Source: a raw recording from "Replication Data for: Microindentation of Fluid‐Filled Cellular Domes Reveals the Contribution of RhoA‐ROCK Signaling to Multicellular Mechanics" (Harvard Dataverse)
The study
Cell monolayers form fluid-filled domes, places where the sheet lifts off the dish. The authors indent domes with a micro-tensiometer to test what RhoA-ROCK signalling does in multicellular mechanics. Most deposited movies, including this one, come from one permeability assay with 4 kDa dextran: nine fields, each recorded twice at '0hr' and twice at '2hr' of Rho activation, with no untreated time-matched control.

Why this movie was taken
It is field 5, labelled '2hr' of Rho activator (Rho Activator II inferred from a folder name; dose unknown), third of four recordings of this field, begun 160 min after the first baseline began. Live monolayer, top view; cell type and species not stated (iPSC-derived choroid-plexus-like epithelium inferred). Grey is 488 nm-excited fluorescence, inferred to be dextran; darker areas then have less dye in the optical section. There is no recorded cell label, domes are not annotated, and the bright specks are unidentified. One confocal plane, 4x/0.2 NA, 3.04 µm/pixel, field 3.1 mm wide; 7 frames, 86 s apart, 0 to 518 s. Dextran and drug addition times are not recorded; no stimulus is recorded during filming. Contrast is fixed within the movie, with the brightest specks clipped, so brightness cannot be compared between movies.

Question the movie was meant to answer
Does the distribution of dextran signal across the monolayer change during these minutes at nominal 2 h of Rho activator, and if so where?

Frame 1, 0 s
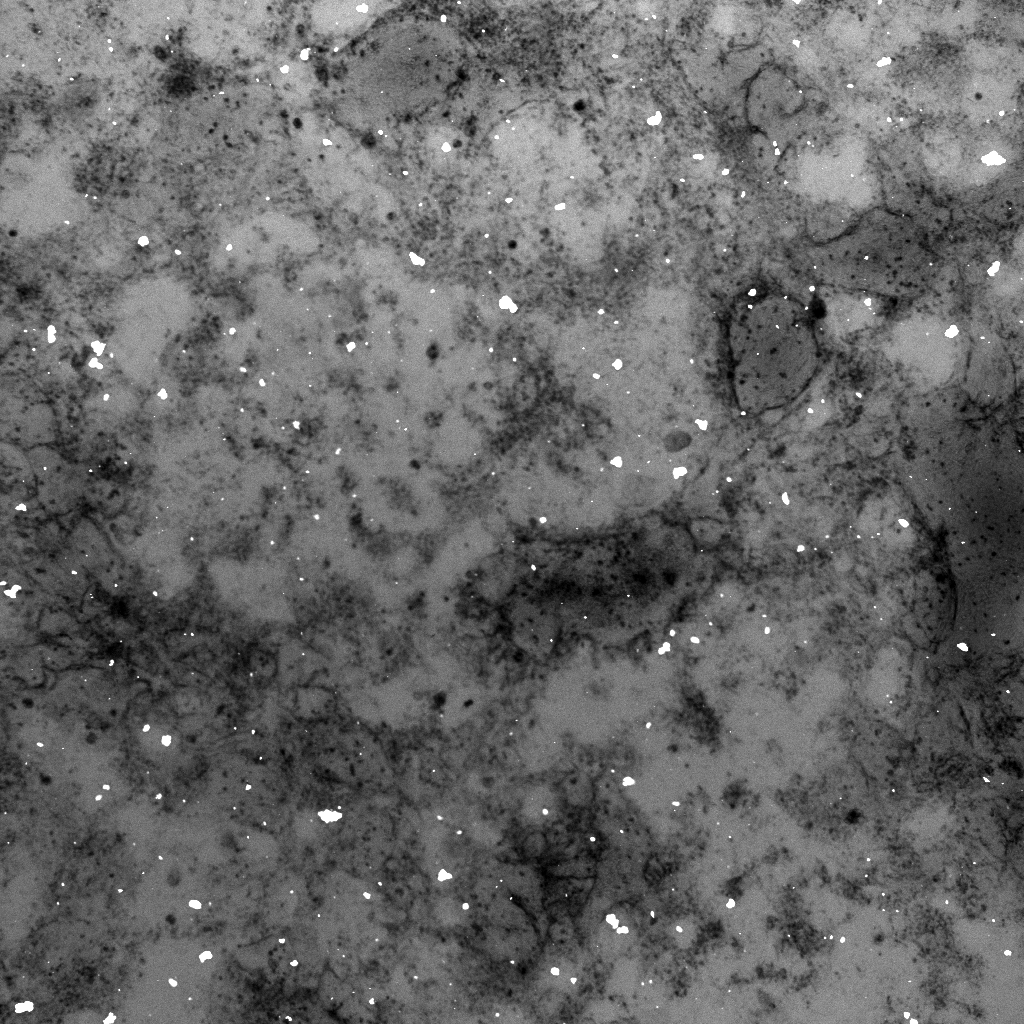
The system is a living epithelial sheet, probably choroid-plexus-like, whose cells are sealed to their neighbours by tight junctions. In such epithelia, ion transport draws water across the sheet, and where the fluid collects beneath it the cells lift off the dish as a dome. A dome therefore depends on pumping, on tight junctions that hold the fluid in, and on actomyosin that carries the wall tension. Rho activators of this type are known to lock RhoA in its active state; ROCK then raises myosin contractility, which can stiffen the sheet but also pull junctions open. The 4 kDa dextran, small enough to pass through loosened junctions, tests that seal.

At nominal 2 h, dextran is already unevenly distributed. Smooth bright patches are probably dye-filled fluid, while mottled dark areas and thin dark lines probably mark cells, folds or debris that displace dye. An oval compartment about 300 by 380 µm, with a sharp dark rim, holds intermediate signal, somewhat below the typical level of the field. A larger smooth region near the edge of the field is among the darkest parts of the sheet. Both could be domes whose walls exclude dextran, the larger one more fully. Intermediate signal in the oval could mean leakage, or dye above or below included in this low-NA section. One frame cannot separate these, or attribute the pattern to Rho.

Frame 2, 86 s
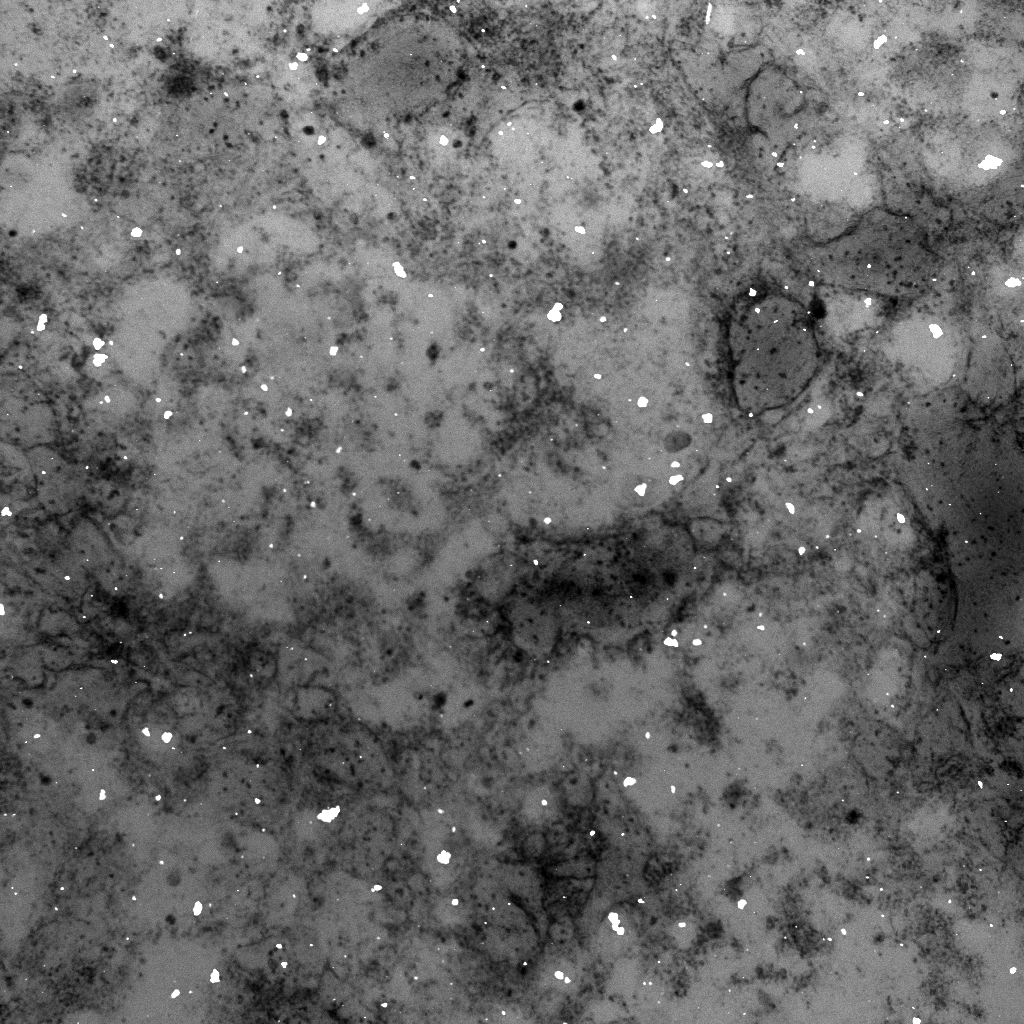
The sheet holds its dextran pattern over these 86 s: the oval compartment keeps its dark rim and intermediate interior, the large dark region does not visibly fill, and the mottled areas stay in register. A 4 kDa dextran typically diffuses a couple of hundred micrometres in water in this time, so gradients in open, connected fluid should have blurred. The patches are therefore probably maintained by dye displaced by cells or by walls slow to leak, not by dye still spreading. No contraction or collapse of a dome is visible either, though slow leakage could escape one interval.

What does move is loose material. Many bright specks shift by tens of micrometres, some apparently by 100 µm or more, in differing directions, while others stay put. The mobile ones are thus not anchored in the sheet and are probably aggregates or debris carried by fluid currents. At least two dark round bodies also shift, perhaps detached cells. None of this reports permeability.

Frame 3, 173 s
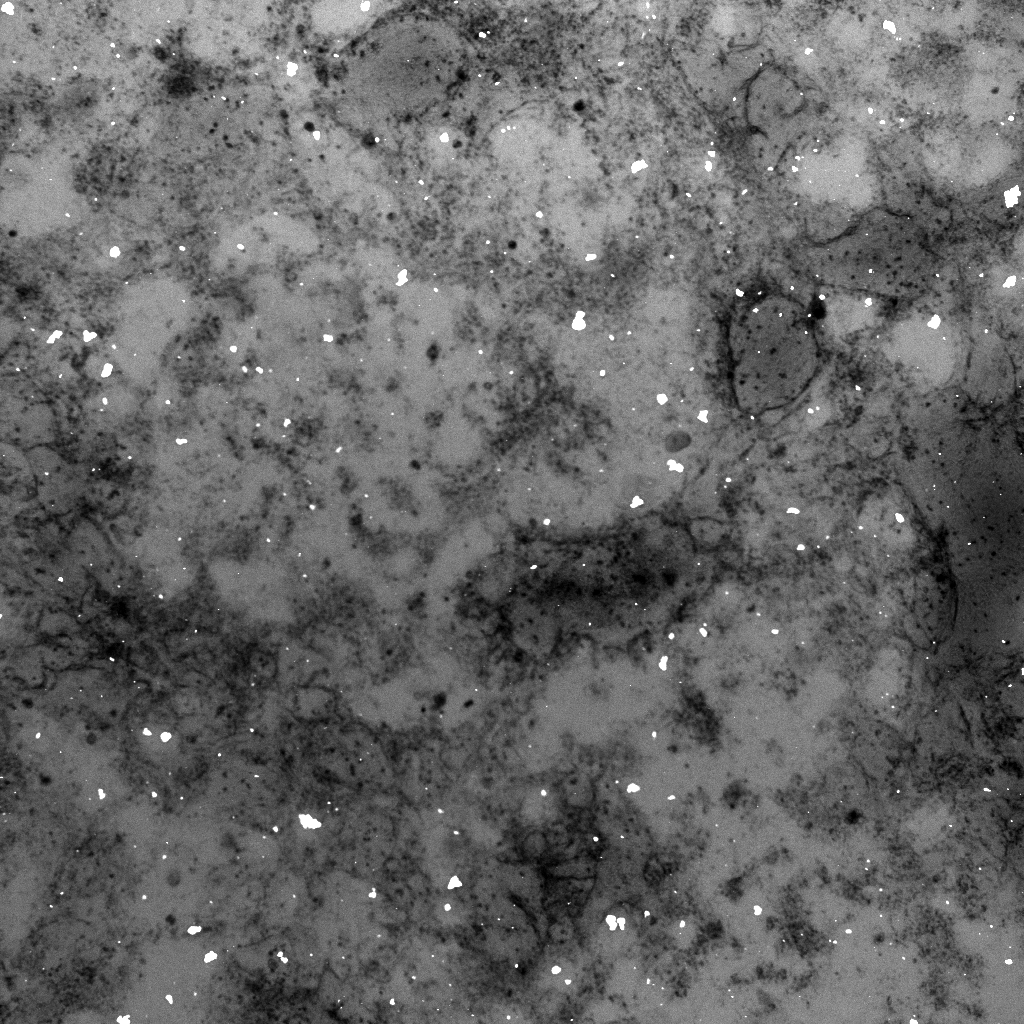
The monolayer again holds its dextran pattern, now for nearly three minutes. The oval compartment keeps its rim, outline and intermediate signal, and the large dark region beside it does not visibly fill. The sheet shows no contraction, dome collapse or local dye entry. If these are domes, any exchange across their walls is too slow to see here, or dye inside and outside had already levelled off before filming. Constancy therefore does not show that the junctions are tight, nor that RhoA is inactive: a steady contractile state reached earlier would look the same.

The small dark dots within the oval stay in register with its rim, so they are probably cells or debris attached to its wall or floor, not particles adrift in a stirred lumen. Elsewhere, several large bright specks again appear displaced by about 70 to 130 µm in differing directions, while neighbours stay put, consistent with loose aggregates in uneven fluid currents.

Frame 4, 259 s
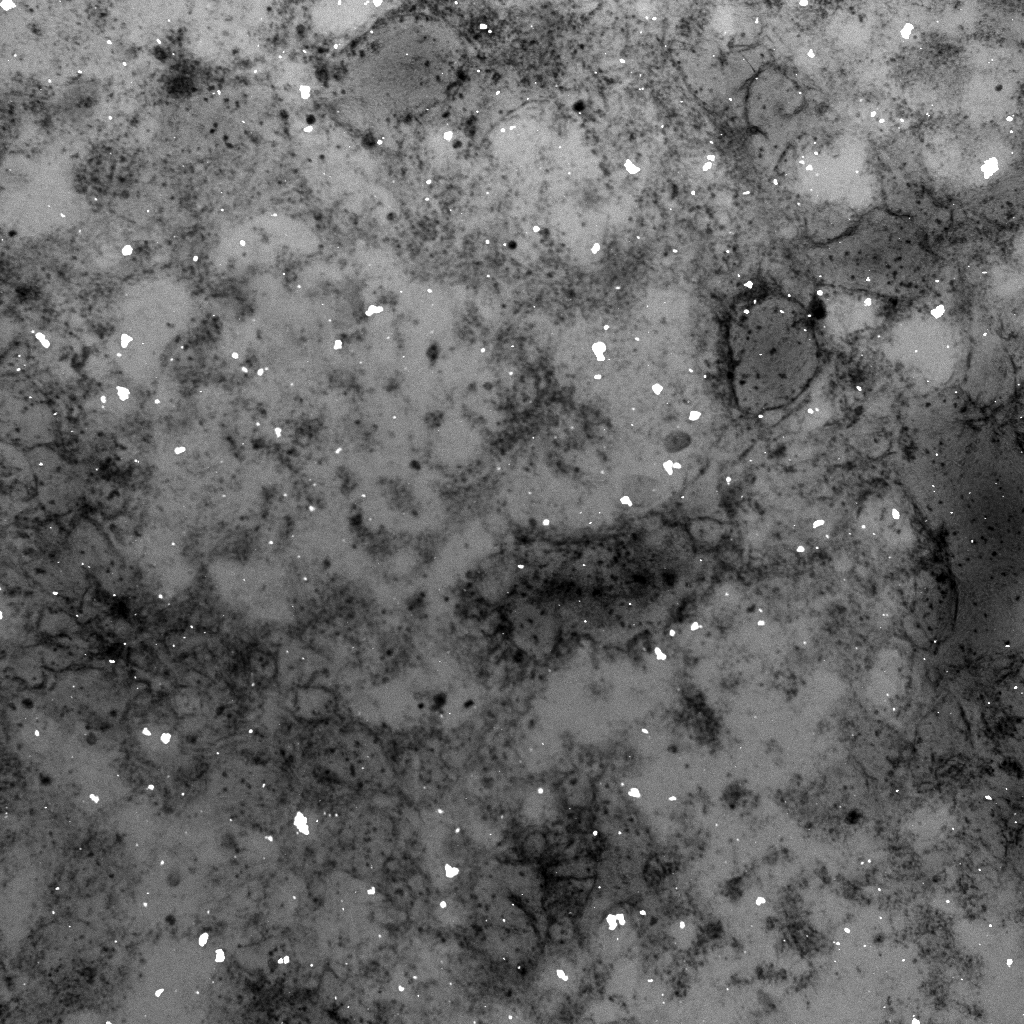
The epithelial sheet still keeps its dextran pattern at over four minutes. The oval compartment has the same rim, shape and intermediate interior, the large dark region beside it has not visibly filled, and the folds and mottled cell areas stay in register. No wall shortens or pulls inward, so any Rho-driven tension is either already balanced or absent.

Several large bright aggregates again appear displaced by about 75 to 130 µm, a net 1 to 1.5 µm/s. Brownian motion would move particles this size only a few micrometres, and crawling animal cells are usually slower, so moving fluid probably carries them. Near neighbours go opposite ways while the sheet itself stays fixed, which rules out stage drift and gives no sign of one stream across the field. Thermal convection could do this, or agitation of the medium if the stage visits other fields between frames. Ciliary beating is a weak candidate even if the cells are choroid-plexus-like, because choroid plexus cilia are largely non-motile, with only transient motility in development (PMC4325912). Small specks also shift over the oval while its dark dots hold still, so those specks probably drift above its wall.

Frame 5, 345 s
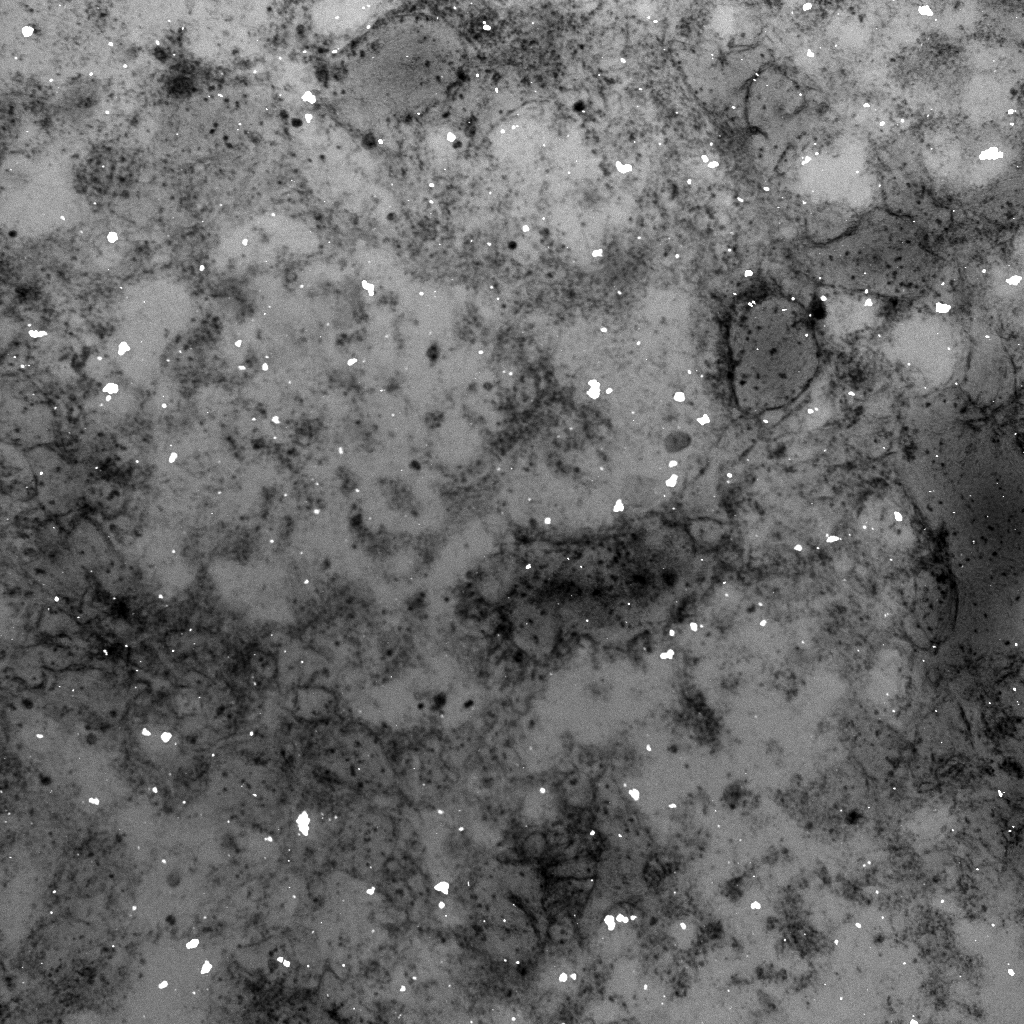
The epithelial sheet still keeps its dextran pattern at nearly six minutes: the oval compartment's rim, interior signal and attached dark dots hold, and the large dark region has not visibly filled. Domes, if that is what these are, neither collapse nor visibly take up dye, so any exchange or contraction is slow on this scale.

The fluid keeps moving loose material. A group of aggregates beside the oval shifts mostly the same way, toward the dark fold, by about 30 to 120 µm, which suggests locally shared flow over several hundred micrometres there; across the whole field the aggregates share no direction. Several clumps also change outline, as if tumbling, which fits suspended aggregates. Two small dark round bodies move about 45 and 50 µm while similar bodies stay put. One of the two is now back within about 4 µm of where it lay at 0 s, after shifting by tens of micrometres in between. It is therefore probably a cell or debris held loosely, by a tether or in a hollow, rather than swept away; the stationary bodies are probably adherent or trapped.

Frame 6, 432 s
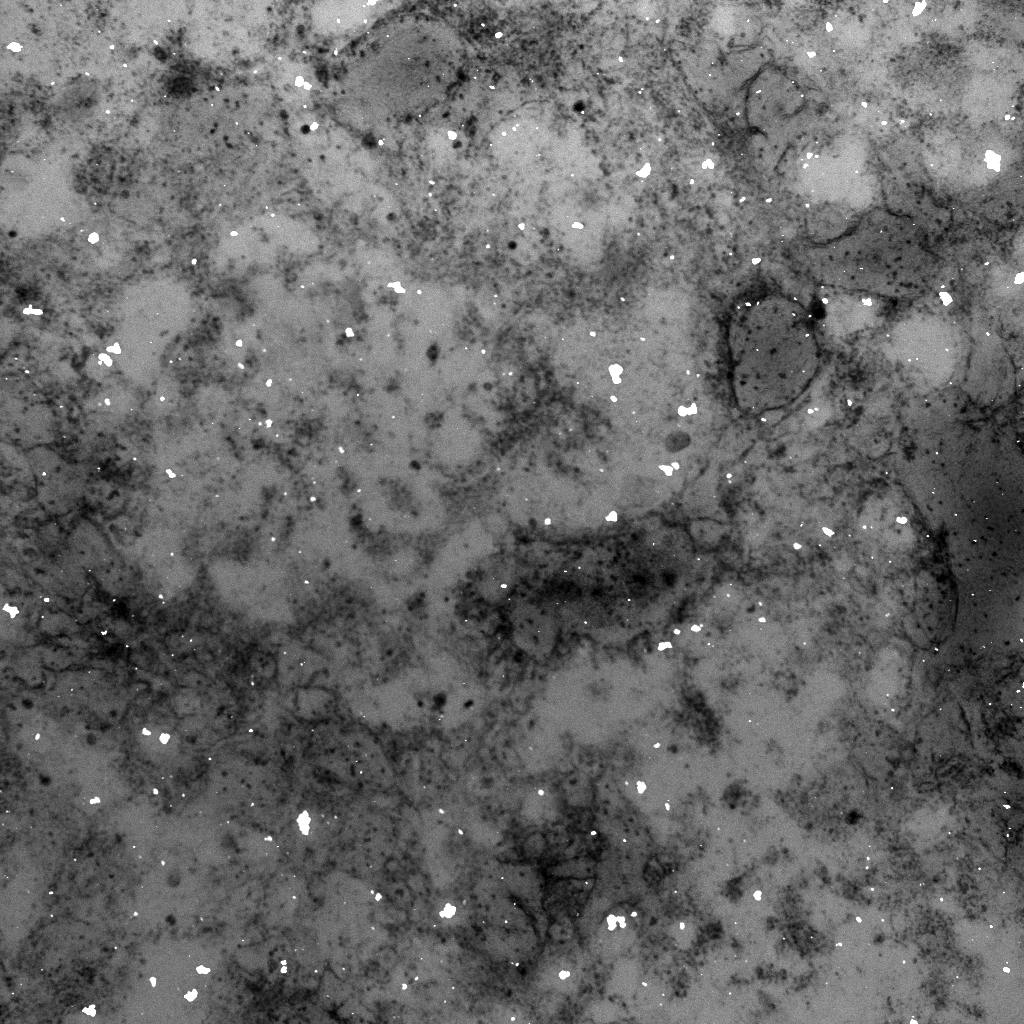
The epithelial sheet still holds its dextran pattern after more than seven minutes. The oval compartment keeps its rim, intermediate interior and attached dots, the large dark region has not visibly filled, and the dense central cell mass stays in register. Nothing suggests a wall contracting, a junction opening or a dome emptying within this interval.

Fluid continues to carry loose aggregates, several by about 60 to 100 µm, while others in the lower part of the field do not move. Beside the oval, one large clump now heads toward it by about 80 µm as another shifts about 40 µm the opposite way, so the shared drift toward the dark fold in the previous interval was not sustained. Two clumps there now seem to touch, which could be a chance meeting, adhesion or overlap in depth. A small dark round body shifts about 35 µm, with a bright speck moving similarly beside it, which fits loose cell material moved by the fluid.

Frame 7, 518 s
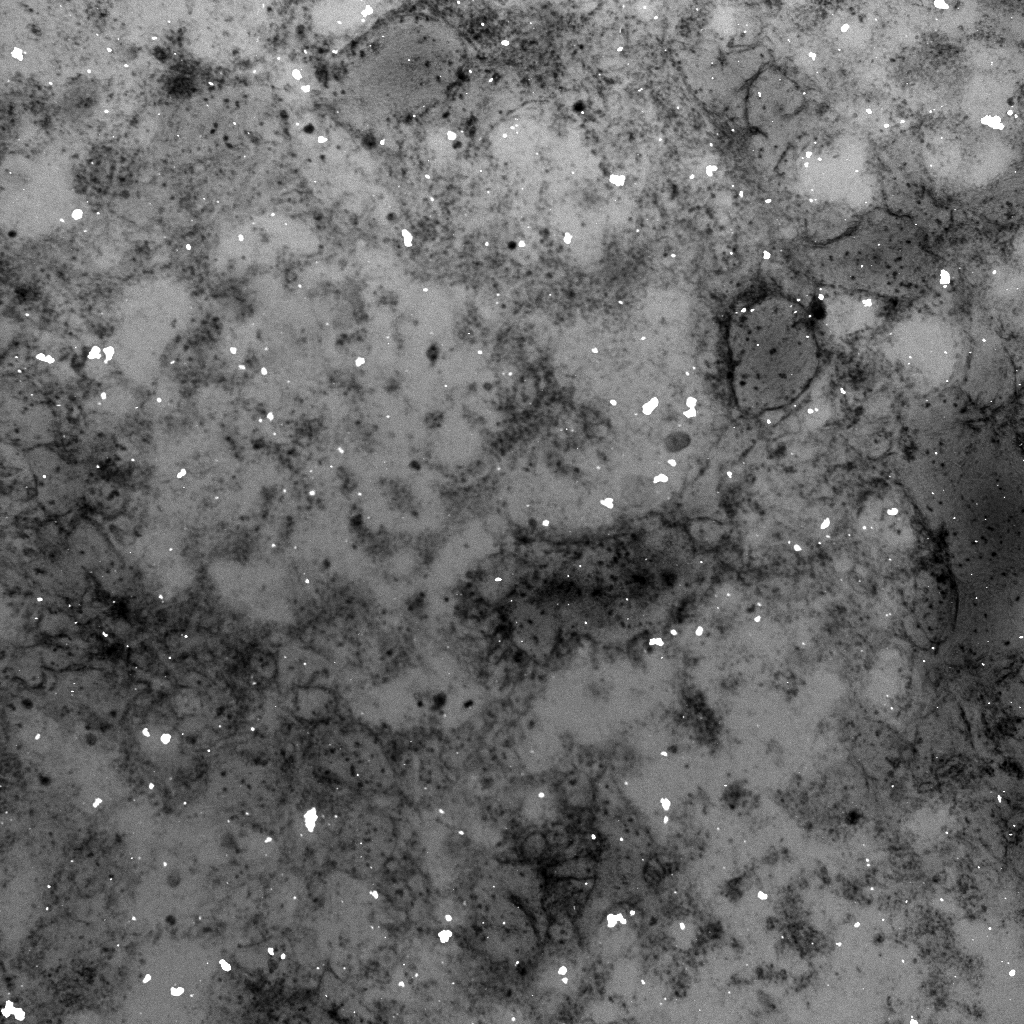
The epithelial sheet ends the recording with essentially the same dextran pattern it began with, 8.6 minutes earlier. The oval compartment keeps its rim, attached dots and intermediate interior, its signal within about 1% of its start once the field-wide trend is removed, and the large dark region has gained only about 2%. The clearest local change is a slow rise of about 4% in the dark central cell mass, too small to call dye entry rather than a slight change of height or focus. Either exchange across the junctions is slow, or dye had already reached a steady distribution. The movie cannot separate these, nor show whether RhoA-ROCK tension shaped the pattern beforehand.

The fluid still moves loose aggregates, some by roughly 60 to 150 µm, while several in the lower part of the field barely shift. Near the oval, the two clumps that came into contact are still together: they hold their place but have turned by roughly 70 to 90°, from side by side to one beyond the other. Turning as a unit favours sticking over overlap in depth. A separate large elongated clump has moved about 145 µm toward the oval.

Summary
The system is a living epithelial sheet, probably choroid-plexus-like. In such sheets, ion pumping draws fluid beneath the cells, tight junctions hold it in, and actomyosin carries the tension of the raised wall. RhoA-ROCK signalling is known to raise that tension and can loosen junctions, letting small tracers such as 4 kDa dextran pass.

From 0 to 518 s, at nominal 2 h of Rho activator, the sheet holds a nearly steady uneven dextran pattern. Bright patches are probably dye-filled fluid, while mottled dark areas are probably cells or debris displacing dye. The dark-rimmed oval, a possible dome, keeps its shape, attached dots and intermediate signal. The larger region near the field edge stays among the darkest, and no wall visibly contracts or collapses.

Throughout, bright aggregates shift, typically by about 30 µm and at most by about 150 µm per interval. They share no direction across the field and change course from one interval to the next, so they wander rather than ride one steady stream. Convection or stage agitation could do this; choroid plexus cilia are largely non-motile (PMC4325912). Others stay nearly fixed, probably resting on or stuck to cells.

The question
No clear redistribution of dextran across the monolayer occurs during these 8.6 minutes. Once a field-wide trend is removed, the oval changes by about 1%, the large dark region by about 2% and the bright patches by under 1%. The largest coherent changes are slow: the dark central cell mass gains about 4% and a mottled dark area on the opposite side from the large dark region loses about 3%. Local shifts of similar size occur in baseline recordings of other fields, so they may be changes in height, focus or illumination, not dye exchange.

The movie answers the question partly. It argues against changes of more than about 5% in these compartments. It does not show whether the junctions are tight, because dye may have equilibrated earlier and its addition time is unknown. It also cannot attribute the pattern to Rho: it contains no baseline, the assay has no untreated time-matched control, and smooth dark compartments with dark rims are already present in baseline recordings of other fields.

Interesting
1. Several rounded compartments keep different dextran levels: the large dark region is darkest, the oval intermediate, and a rounder area near the top of the field close to the typical level. They may differ in height, leakiness or age. I am confident that the difference persists, but not of its cause. Confocal z-stacks with a membrane label, then photobleaching inside each, would separate height from exchange.

2. A small dark round body, about 14 µm across and absent at 0 s, appears beside a dark cluster below the central cell mass by 86 s, shifts about 40 µm by 173 s, and then stays within about 20 µm to 518 s. It may be a detached cell or debris that settled or stuck. I am fairly sure of its arrival and persistence, not of its identity. A nuclear and viability stain with faster imaging would test this.

3. A smooth oval body, roughly 80 by 56 µm, stays beside the dome-like oval while aggregates move nearby, keeping its size and darkening by about 5% relative to its surroundings. It could be a closed cell cyst anchored to the sheet, or a trapped bubble or droplet. My confidence in a cyst is low. Higher-magnification z-imaging with nuclear and ZO-1 labels would tell.

